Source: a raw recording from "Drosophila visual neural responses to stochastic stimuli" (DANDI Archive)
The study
The authors image neurons of the motion-detection circuit in the optic lobe of living Drosophila during visual stimulation. They alter ion channel expression in single cell types to ask how the timing of excitatory and inhibitory inputs relates to the speed tuning of the direction-selective cells T4 (light edges) and T5 (dark edges).

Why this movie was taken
It is one of many recordings in the collection and was not chosen for what it shows. This is a female control fly with no manipulation listed (Mi1_GC6f); other recordings are of flies with dominant-negative potassium channels in Mi1. Mi1 neurons, excitatory medulla inputs to T4, carry GCaMP6f (grey, brighter when calcium rises). One two-photon panel, excitation 930 nm. The clip runs 0 to 59.69 s in 195 frames, each an average of 4 raw frames (about 0.31 s, taking the stated 13 Hz as correct; the series header says 3 Hz). It is a short excerpt, raw frames 2213-2992 of 10105. Averaging and 1 px smoothing blur fast changes. Contrast is fixed; bleaching is uncorrected. Frames appear already motion-corrected, so jumps or black margins can occur. Stripes or uniform flicker are probably stray stimulus light. What was shown during the clip is not stored. Scale not recorded; the picture may be rotated or mirrored.

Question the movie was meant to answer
How, if at all, does calcium in Mi1 neurons of an unmanipulated fly change over time during a visual stimulus session?

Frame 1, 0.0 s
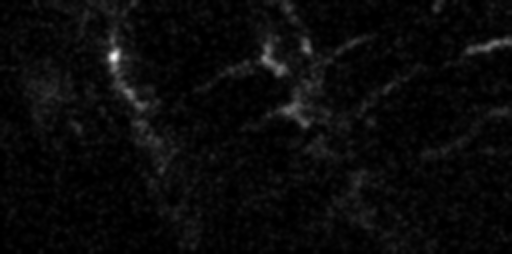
Mi1 neurons are columnar cells of the medulla, roughly one per point in the fly's visual field. From other work, each sends a single neurite down its column and branches mainly in layers M1, M5 and M9-10. Light hyperpolarizes the lamina neuron L1, which lowers its glutamate release, and Mi1 depolarizes to brightening. Glutamate-gated chloride channels (GluClα) are needed for this, but L1's targets still respond when they alone lose GluClα, and GABA acting through Rdl receptors contributes too, so relief from inhibition reaches Mi1 by more than one route (PMC6845231). Calcium then enters, and Mi1 releases acetylcholine onto T4 dendrites in M10. Here GCaMP6f reports that calcium in an unmanipulated fly, giving a baseline for asking how Mi1's potassium channels shape the timing of excitation reaching T4.

At this moment a few Mi1 processes stand out while much of the neuropil stays dim. Thin neurites, probably axons running along their columns, lead to short branched swellings in the middle of the field, probably an arbor layer such as M5. Another set of terminals forms a curved band to one side, with one especially bright varicosity, perhaps in M1 or M9-10; the layers cannot be assigned for certain. One frame cannot separate higher calcium from more indicator or better focus, so whether any cell is responding depends on how these arbors change next.

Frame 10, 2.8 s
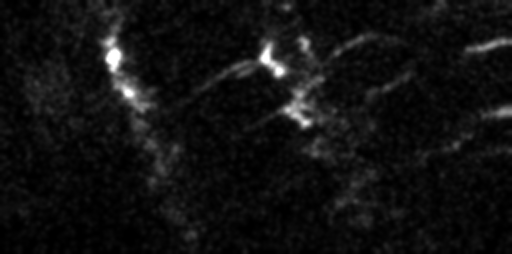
Several Mi1 neurons raise their calcium together, twice in this interval, probably because a brightening reached neighbouring points of the visual field at once. The first rise is brief and uneven. At 1.5 s the varicosity, its adjacent terminals, the middle arbor and the lower edge neurite brighten for one averaged frame, while the upper mid-field arbor gains only modestly; all fall back by 1.8 s. The second, at 2.8 s, is much stronger in the arbors: within one frame (0.3 s) the upper and middle arbors more than double, along with the neurites leading to them and the terminals in the curved band.

The arbors keep their shape and place and the dark surroundings barely change, which favours calcium entry over stray stimulus light, though a small focus shift is not excluded. A rise along whole processes fits what other work shows: Mi1 signals largely by graded depolarization, which would spread through its compact neurite and open calcium channels in several layers. If so, acetylcholine release onto T4 should be rising too, but this movie does not show it. Whether the signal decays next will test this reading.

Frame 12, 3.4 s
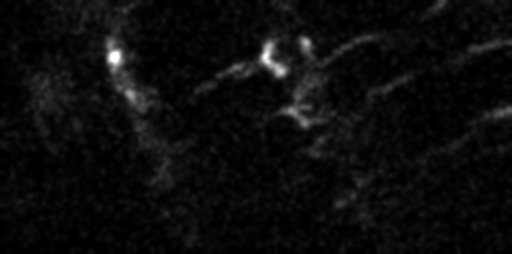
The Mi1 neurons' calcium now falls, so the rise was transient, as the calcium-entry reading predicted. The neurons do not decline in step. At 3.1 s the upper mid-field arbor and its small neighbour are still gaining and the middle arbor is close to its peak, while the curved band and edge neurites have started to fade. By 3.4 s all are dimmer, the middle arbor most, along with several neurites. The small neighbour and the neurite running toward the band follow the upper arbor closely, so they probably belong to one Mi1 cell. The staggered timing between groups would fit columns that each follow the light at their own point of the visual field, though fine branches also change slightly in outline, so a small focus shift may contribute.

Probably Mi1 repolarizes as the light dims or its response adapts, calcium channels close, and pumps and exchangers clear the calcium. In other recordings a lasting light step gives Mi1 a calcium peak followed by a lower plateau (PMC13211874). Potassium channels likely help end the depolarization, but this control movie cannot show their share. GCaMP6f itself takes a few tenths of a second to decay, so the voltage may have fallen sooner.

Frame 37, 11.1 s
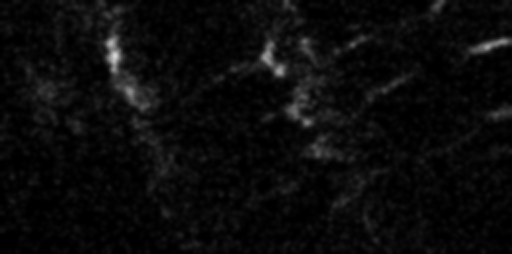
Calcium in the Mi1 neurons keeps rising and falling together in bouts lasting about a second or less, instead of settling after the transient. Both main arbors, the varicosity and several neurites are bright again at 4.0-4.6 s, drop within one averaged frame to a deep trough at 4.9 s, and recover by 5.5 s, when the upper arbor has doubled. A weaker peak at 6.8 s gives way to another shared low at 7.4 s. Swings this quick are near the speed of GCaMP6f itself, so calcium entry probably follows a rapidly changing drive rather than adapting slowly.

The columns then part company. At 8.0-8.3 s the varicosity, the curved band and the upper edge neurite surge, the neurite reaching nearly twice its 7.4 s level, while the upper arbor stays dim and has its own minimum at 8.9 s. The upper and middle arbors recover only moderately near 9.5-9.8 s, and most processes are low again by 10.2-10.8 s before the varicosity and upper arbor pick up slightly at 11.1 s. Opposite changes like those at 8.3 s argue against stray light and fit columns driven partly separately, but branch outlines shift, so a focus change could account for part of this.

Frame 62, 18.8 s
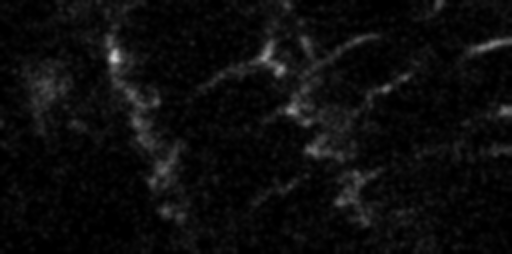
Mi1 calcium goes through another shared rise and fall, then the balance of activity shifts between columns. The varicosity and its adjacent terminals surge at 11.7-12.0 s; the upper mid-field arbor and its small neighbour climb until 12.3 s, when the varicosity is already fading. By 13.9 s nearly all processes, including both edge neurites, are dim, and apart from a small lift at 14.2 s they stay low until 14.8 s, as a common drop in drive would produce. Recovery is strongest in the varicosity, at 16.0 s, and the upper arbor and upper edge neurite follow at 16.6 s.

At 18.2 s the low arbor next to the middle one more than doubles within one averaged frame, and the far end of the curved band brightens too, while the upper arbor hardly changes. By 18.8 s the varicosity and upper arbor have faded, but those two regions are still well above their 16.3 s level. Matching changes in two layers are what one would expect if the same Mi1 neurons supply both, with neighbouring columns now receiving more excitation. However, several neurites also look sharper and more continuous and the band's branches change outline, so tissue moving through focus may explain part of this shift.

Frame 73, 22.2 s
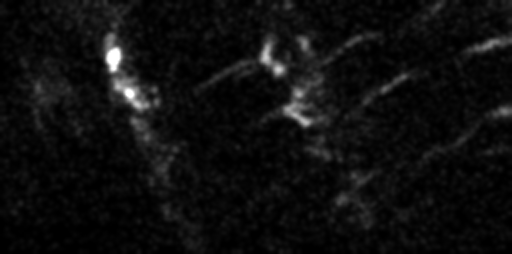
Mi1 calcium dips, surges broadly for one averaged frame, then surges again with the varicosity group strongest. At 19.4 s the upper mid-field arbor and the far end of the curved band are bright while the varicosity is weak. By 20.0-20.3 s the middle and lowest arbors are low and the upper arbor has fallen to a moderate level. At 21.5 s almost every process brightens at once: the varicosity and its adjacent terminals most, but also the upper, middle and lowest arbors, the far band and both edge neurites. Nearly all drop back by 21.9 s. At 22.2 s the varicosity, its neighbours and the middle arbor exceed their earlier peak, whereas the lowest arbors, the far band and the upper edge neurite stay below theirs.

Two pulses within a second probably mean that Mi1 was depolarized twice in quick succession, first across many columns and then more selectively. The unequal second pulse argues against stray light and fits excitation reaching some points of the visual field more than others. The layer pairing I suggested holds only loosely, because at 19.4 s the far band brightened while the low arbor beside the middle one dimmed; the two may belong to different cells. Some neurites also become more continuous, so focus may contribute.

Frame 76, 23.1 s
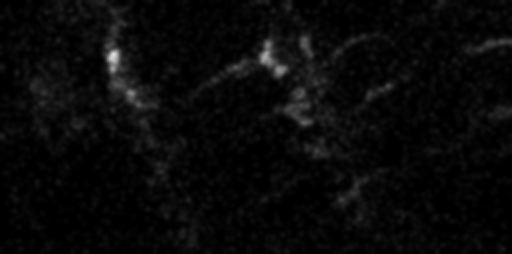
The Mi1 neurons now lose calcium, and their falls are staggered until a last common drop. The terminals beside the varicosity are already fading at 22.5 s, while the upper mid-field arbor and its small neighbour are still gaining. The varicosity itself falls clearly by 22.8 s, though its signal was saturated before that, so its decline may have begun sooner. The middle arbor loses some signal by 22.8 s and nearly half of what remains by 23.1 s, when the upper arbor has also dropped by about a third from its 22.5 s peak. Several neurites fade too, the lower one at the edge almost to background.

A fall within about a second, most of it in the last averaged frame for the arbors, is not much slower than GCaMP6f's own decay, so calcium entry probably dropped sharply. The likely cause is a dimming shared by these columns: L1 would release more glutamate, and the chloride channels it opens would help repolarize Mi1. The main arbors keep their outlines, which favours a calcium fall, but a small shift in depth could still dim the thin neurites.

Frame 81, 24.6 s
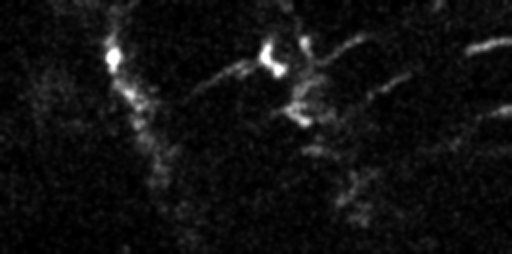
The Mi1 neurons regain calcium, with the varicosity ahead of the mid-field arbors, so the fall at 23.1 s was a brief trough. At 23.4 s the varicosity and its adjacent terminals have already brightened strongly, while the upper arbor is still low. The upper arbor is brighter at 23.7 s and strong by 24.0 s, and the middle arbor and far part of the curved band follow. After a slight dip at 24.3 s, all the main arbors, the small neighbouring process, the varicosity and both edge neurites step up together at 24.6 s, the upper and middle arbors by about a third in one averaged frame.

This staircase spans more than a second and is slower than the abrupt rise at 2.8 s, so excitation probably came in successive brightenings that reached the varicosity's column first and then many columns together. Weaker inhibition downstream of L1 would let Mi1 depolarize and its calcium channels reopen. The largely stable shape of the upper arbor and the dark surroundings favour calcium entry, but the middle and lowest arbors change outline, so refocusing may add to their gain.

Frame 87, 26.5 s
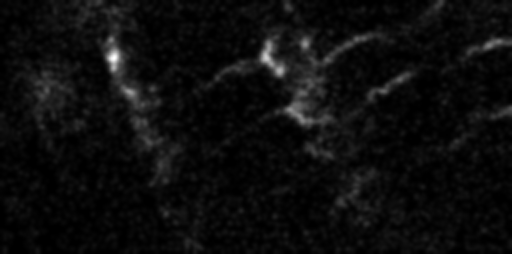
The Mi1 neurons reach the top of their shared rise at 24.9 s, then lose much of that calcium and keep fluctuating together at an intermediate level. By 25.2 s the upper mid-field arbor, its small neighbour, the middle arbor, the far part of the curved band and the edge neurites are all dimmer. The arbors and the varicosity then rebound at 25.5 s, dip at 25.8 s, rebound at 26.2 s and dip again at 26.5 s. The upper arbor changes by about a quarter to a third each way, its separate lobes move alike and other cells join in, so these are probably small shared pulses rather than noise.

A large fall in one averaged frame is about as fast as GCaMP6f can report, so calcium entry probably dropped abruptly across these columns, as expected if a common dimming let L1 inhibit Mi1 again. The rebounds fit drive that returns within a few tenths of a second. Calcium does not reach the 23.1 s low in the upper arbor's neighbours, so some drive may persist. Two neurites beside the mid-field arbors brighten with them at 26.2 s but stay fairly bright at 26.5 s, when the arbors dim and the middle arbor changes outline, so a focus shift may contribute.

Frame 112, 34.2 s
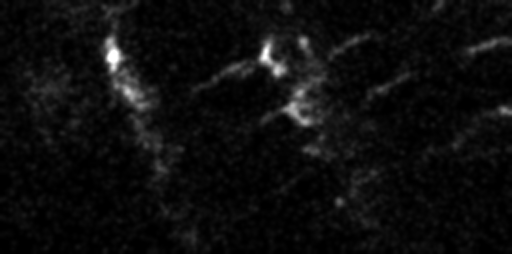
The Mi1 neurons go through calcium rises that involve different sets of processes, separated by shared lows. At 27.1-27.7 s the middle arbor, the low arbor beside it and the upper edge neurite are bright while the varicosity is modest; a short rise at 28.0 s includes the upper arbor, and by 28.9 s the varicosity and upper arbor are dim. At 29.9-30.2 s the varicosity, most of the curved band and the upper edge neurite are bright, yet the upper and middle arbors are weak. Most processes are low at 31.7 s. The varicosity and upper arbor then recover together, each roughly doubling by 32.3 s, dip at 32.9 s, and climb again. By 34.2 s both arbors, the neurites running from them toward the band, the varicosity and its adjacent terminals are strong, while the upper edge neurite stays modest.

This changing membership argues against stray light and fits excitation reaching different columns each time. Graded depolarization should spread through one compact Mi1, so the mismatch at 30.2 s suggests that the varicosity and upper arbor belong at least partly to different cells. Their layout agrees: the upper arbor's neurite points to a part of the band beyond the varicosity. However, the middle arbor changes outline at 30.2 s, so a focus shift may contribute.

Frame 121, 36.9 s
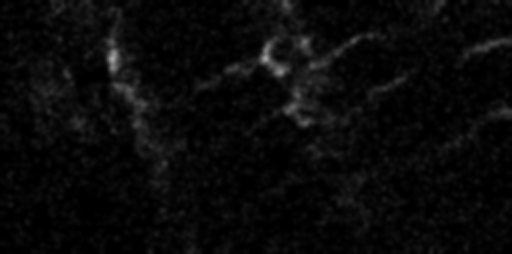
The Mi1 neurons lose calcium in steps after their shared rise, the middle arbor first. The mid-field arbors and the terminals beside the varicosity dim by 34.5 s. At 35.1 s the middle arbor, those terminals and the lower edge neurite rebound, but the upper arbor only partly. After another general dip at 35.7 s, which includes the varicosity, the band recovers at 36.0 s and the upper arbor by 36.3-36.6 s, while the middle arbor keeps declining. The varicosity and upper arbor then both fall steeply between 36.6 and 36.9 s.

Repeated partial recoveries suggest fluctuating excitation rather than one response being cleared: Mi1 probably repolarizes and reopens its calcium channels as inhibition waxes and wanes. The middle arbor's earlier loss, while the upper arbor still recovers, fits columns released from excitation at different moments. The last drop is shared by the varicosity, both main arbors and most of the band, and the branch pattern of the upper arbor stays close to normal as its outline opens toward a ring. A common calcium fall therefore explains it well, although thinner-looking terminals leave room for a small depth shift.

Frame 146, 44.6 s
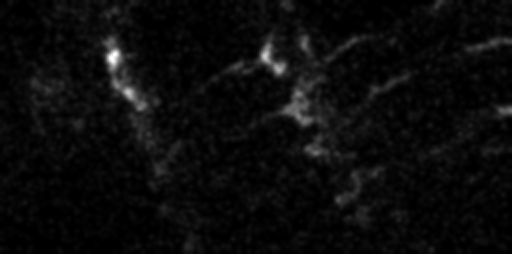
The Mi1 neurons go through a run of short calcium surges that differ in which processes take part. At 37.2-37.6 s the varicosity doubles within one averaged frame and saturates, its adjacent terminals, the upper arbor and the edge neurites brighten, but the middle and lowest arbors stay low. At 38.8 s the middle arbor doubles instead. By 39.4 s calcium is high in the varicosity, the band, the middle arbor and, a frame later, the lower edge neurite, while the upper arbor is weak. Most processes are low at 40.0 s. A moderate rise at 41.2-41.6 s includes the upper arbor, the far band and then the varicosity, before a deep shared trough at 42.2-42.5 s. At 43.4-43.7 s the varicosity and adjacent terminals surge again, with the far band faint, and after a dip they, the arbors and especially the lowest arbor are fairly bright at 44.6 s.

The mismatch seen at 30.2 s recurs at 39.4 s, and the middle and upper arbors also separate at 37.6 s. This strengthens the idea that these processes belong at least partly to different Mi1 cells, depolarized at different moments as inhibition lifts from each column. Several rises fill most of their range within 0.3 s, so calcium entry probably starts abruptly. The lowest arbors' sharper branches at 44.6 s, however, suggest some refocusing.

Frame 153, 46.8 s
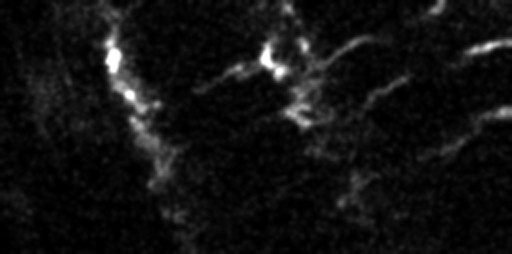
The Mi1 neurons share a moderate rise at 45.5 s, drop to a common calcium trough, and then surge together, this time with the upper mid-field arbor and the varicosity in step. The upper arbor dims slightly at 44.9 s, but by 45.5 s it, the varicosity and the terminals are brighter than at 44.6 s. Nearly all processes are weak at 46.2 s. Recovery begins at 46.5 s, and by 46.8 s the varicosity is saturated and the upper arbor, both edge neurites and the curved band are bright, including its far part, which stayed faint at 43.4 s.

Most of the arbor and far-band rise comes within one averaged frame, as at 2.8 s, so a brightening probably relieved inhibition in many columns at once, letting Mi1 depolarize and calcium enter quickly. Shared timing does not undo the case for separate cells, since common drive could recruit both. The low arbor beside the middle one gains nothing and stays below its 44.6 s level, while the lowest arbor beyond it brightens moderately, so drive may be uneven. However, the band's branches look crisper and the middle arbor changes outline, so refocusing probably adds to the gain.

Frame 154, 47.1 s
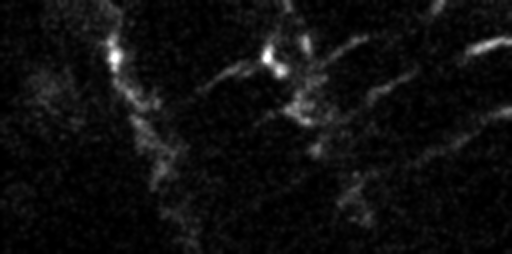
The Mi1 neurons begin losing calcium within one averaged frame of the surge, most clearly in the curved band. The terminal just past the varicosity falls from near saturation to a modest level, and the varicosity's saturated core shrinks. The upper mid-field arbor, middle arbor and lower edge neurite dim less, while the upper edge neurite stays bright.

A drop this fast is near the limit of GCaMP6f's decay, so calcium entry at 46.8 s was probably a brief pulse, cut short as L1's inhibition returned and Mi1 repolarized. The uneven loss would fit columns released from excitation at different moments. However, a small spot appears below the middle arbor, the lowest arbors and the neurite running toward the lower edge become more continuous, and the band's branches change outline. Those gains beside losses suggest that a depth shift contributes, so the size of the calcium fall is uncertain.

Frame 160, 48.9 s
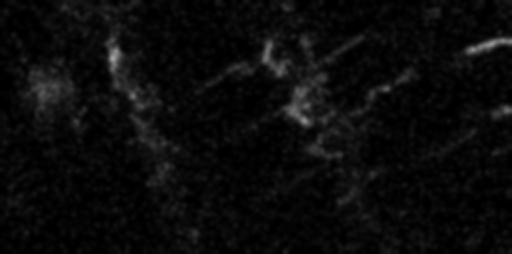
One Mi1 group, the upper mid-field arbor with its small neighbour and neurite, takes in more calcium while the curved band's varicosity declines, so excitation again differs between columns. The upper arbor dips only at 47.1 s and is back at its 46.8 s peak by 47.7-48.0 s, so the brief pulse I proposed at 47.1 s does not describe this arbor. The far part of the band brightens with it, and the upper arbor's neurite points toward that part, so they may belong to the same cell or its neighbours. The middle arbor is strongest at 47.4 s and fades more gradually. The low arbor beside it peaks later, at 48.3 s, while the upper arbor loses most of its signal between 48.0 and 48.6 s. By 48.9 s most arbors and the band are dim.

That drop is close to GCaMP6f's own decay, so calcium entry probably stopped abruptly as Mi1 repolarized, perhaps under renewed inhibition. The upper edge neurite, at its brightest of the clip so far, holds until 48.3 s and then halves by 48.9 s, a fall that starts later than the upper arbor's and favours separately driven columns. A diffuse patch beyond the band, possibly an out-of-focus cell body, peaks at 48.3 s with the neurite beyond the middle arbor. The patch could belong to a cell in those columns, or a slow depth shift could brighten them together.

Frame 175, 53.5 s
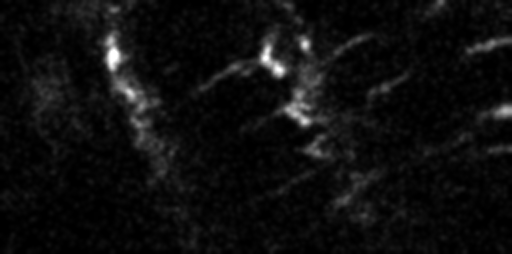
The Mi1 neurons stay fairly low for about two seconds, then regain calcium in two steps. A weak rise moves into the far part of the curved band and the low arbor beside the middle one at 49.8-50.5 s while the middle arbor stays dim, and almost everything is low by 51.1-51.7 s. At 52.0-52.3 s the varicosity and upper arbor recover together, the upper arbor doubling from its low. The upper arbor then slips back and waits while the varicosity climbs to saturation at 52.9 s with its adjacent terminals. The middle arbor strengthens by 53.2 s, and the upper arbor, its small neighbour, the middle arbor and the lower edge neurite surge together at 53.5 s.

The first step probably reflects inhibition lifting from several columns at once. The plateau in one group while the other still rises supports separate Mi1 cells, or calcium channels recruited differently in different layers of one cell. The far band and low arbor rising together at 50.5 s, as at 18.2 s, would fit cells that supply both layers. The upper arbor keeps its shape as it brightens, favouring calcium entry, whereas the lowest arbors' changing outlines suggest some refocusing. The upper edge neurite barely changes, so it does not join this surge.

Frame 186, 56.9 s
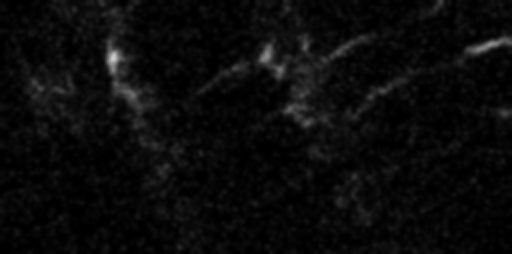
The Mi1 neurons go through one more dip and shared surge, then lose most of their signal, although the last drop is probably only partly calcium. The varicosity, both main mid-field arbors and the lower edge neurite dim by 54.2 s. At 54.8 s the varicosity and adjacent terminals have recovered while the arbors remain low; the varicosity saturates at 55.1 s and all are bright by 55.4 s. The varicosity leads here by about two averaged frames, as at 23.4 s, but not in every surge: it rose in step with the upper arbor at 46.8 and 52.3 s. The lead would fit excitation that sometimes reaches the varicosity's column first.

After a dip at 55.7 s the upper arbor and varicosity are high again at 56.3 s, so calcium entry is probably renewed rather than simply sustained. By 56.9 s both are much dimmer, and the lower edge neurite is nearly gone. Renewed inhibition could repolarize Mi1 this quickly. However, the upper edge neurite is brighter, the neurite beyond the arbors extends further, and the diffuse patch gains texture, so a depth shift may exaggerate the calcium fall.

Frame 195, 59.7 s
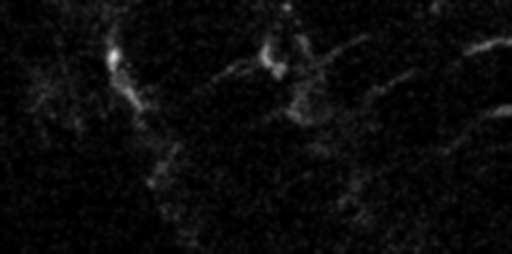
The Mi1 neurons complete their fall and then regain calcium modestly, well short of the earlier surges. The varicosity keeps dimming to a low near 57.9 s, with the arbors and band also low, so the drop at 56.9 s was probably largely real. The varicosity recovers first, by 58.5 s; the middle arbor follows at 58.8 s and the upper arbor peaks at 59.1 s, and the lower edge neurite gains gradually. At 59.7 s the varicosity and adjacent terminals are stronger while both arbors have faded somewhat, so the two groups separate again.

A gradual rise would fit inhibition lifting slowly, or weakly, from several columns, so that Mi1 depolarizes modestly. But the upper arbor opens into a hook and the terminals sharpen into a thin streak at 59.7 s, so refocusing may explain part of the late difference. Over this minute, Mi1 calcium repeatedly rises and falls with partly shared timing; without the stimulus record, those changes cannot be assigned to particular light events.

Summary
From other work, Mi1 neurons carry brightening signals through the medulla: light lowers L1's glutamate release, inhibition lifts, Mi1 depolarizes, calcium enters, and acetylcholine excites T4. GluClα is essential in this pathway, but the sign change is shared with GABAergic synapses (PMC6845231). Here GCaMP6f shows only the calcium step.

Calcium in the mid-field arbors is low at first, rises briefly at 1.5 s, jumps at 2.8 s, and then rises and falls repeatedly at irregular intervals, often within a second. Shared troughs occur near 4.9, 7.4, 13.9-14.5, 42.2-42.5, 46.2 and 57.9 s, and broad surges near 2.8, 5.5, 21.5, 24.9, 46.8, 53.5 and 55.4 s. A little over half of the change in twelve followed processes is common to them. In other episodes they diverge: the varicosity is bright while the upper arbor is weak at 8.3, 30.2 and 39.4 s, and the reverse holds at 19.4 and 48.0 s. Recovery is only modest by 59.7 s.

Probably, fluctuating inhibition drives several columns, partly together and partly separately. Changing branch outlines, for example at 18.8 and 46.8 s, mean that small depth shifts may also alter the signal.

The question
The movie answers partly. Mi1 calcium in this control fly is not steady: it fluctuates repeatedly, with many changes within one averaged frame. The best evidence is the rise at 2.8 s, the trough and rebound at 4.9-5.5 s, the pulses at 21.5 and 22.2 s, and the trough and surge from 46.2 to 46.8 s. They occur in many processes while sideways movement is slight and darker regions change far less. Another recording of this fly also fluctuates, with less sharing between its brightest processes. The main arbors show no lasting gain or loss over the minute, though uncorrected bleaching and focus limit that statement. Without the stimulus record, I cannot call these changes light responses, measure their delay, or judge the role of potassium channels.

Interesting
1. The varicosity and upper arbor sometimes separate (8.3, 30.2, 39.4, 48.0 s) and sometimes rise together (2.8, 32.3, 46.8 s). They probably belong to different Mi1 cells, since the upper arbor's neurite points to another part of the band, but calcium channels may instead be recruited differently between layers of one cell. The varicosity leads in some surges (23.4, 54.8 s), yet over the clip the best match is within the same frame. I am fairly sure of the mismatch, less of its cause. Labelling single Mi1 cells and imaging both layers with voltage and calcium indicators would test this.

2. Broad rises and troughs recur irregularly. They could follow the stimulus, but behavioural state or brain movement could also contribute; octopamine is known to alter motion-sensitive neurons further along the fly's visual pathway (PMC4443275). My confidence in a physiological origin is moderate to good. A uniform grey screen, tracking of the fly's movement, and a calcium-insensitive red marker would separate these.

3. The diffuse patch beyond the band follows the upper edge neurite and the neurite beyond the middle arbor, most clearly at 48.3 s, but not the varicosity. It may be the body of a Mi1 cell in those columns, with calcium that rises along with its neurite, or slow depth shifts may brighten all of them together. I am unsure which. Imaging a volume rather than one plane, with a calcium-insensitive marker, would decide.

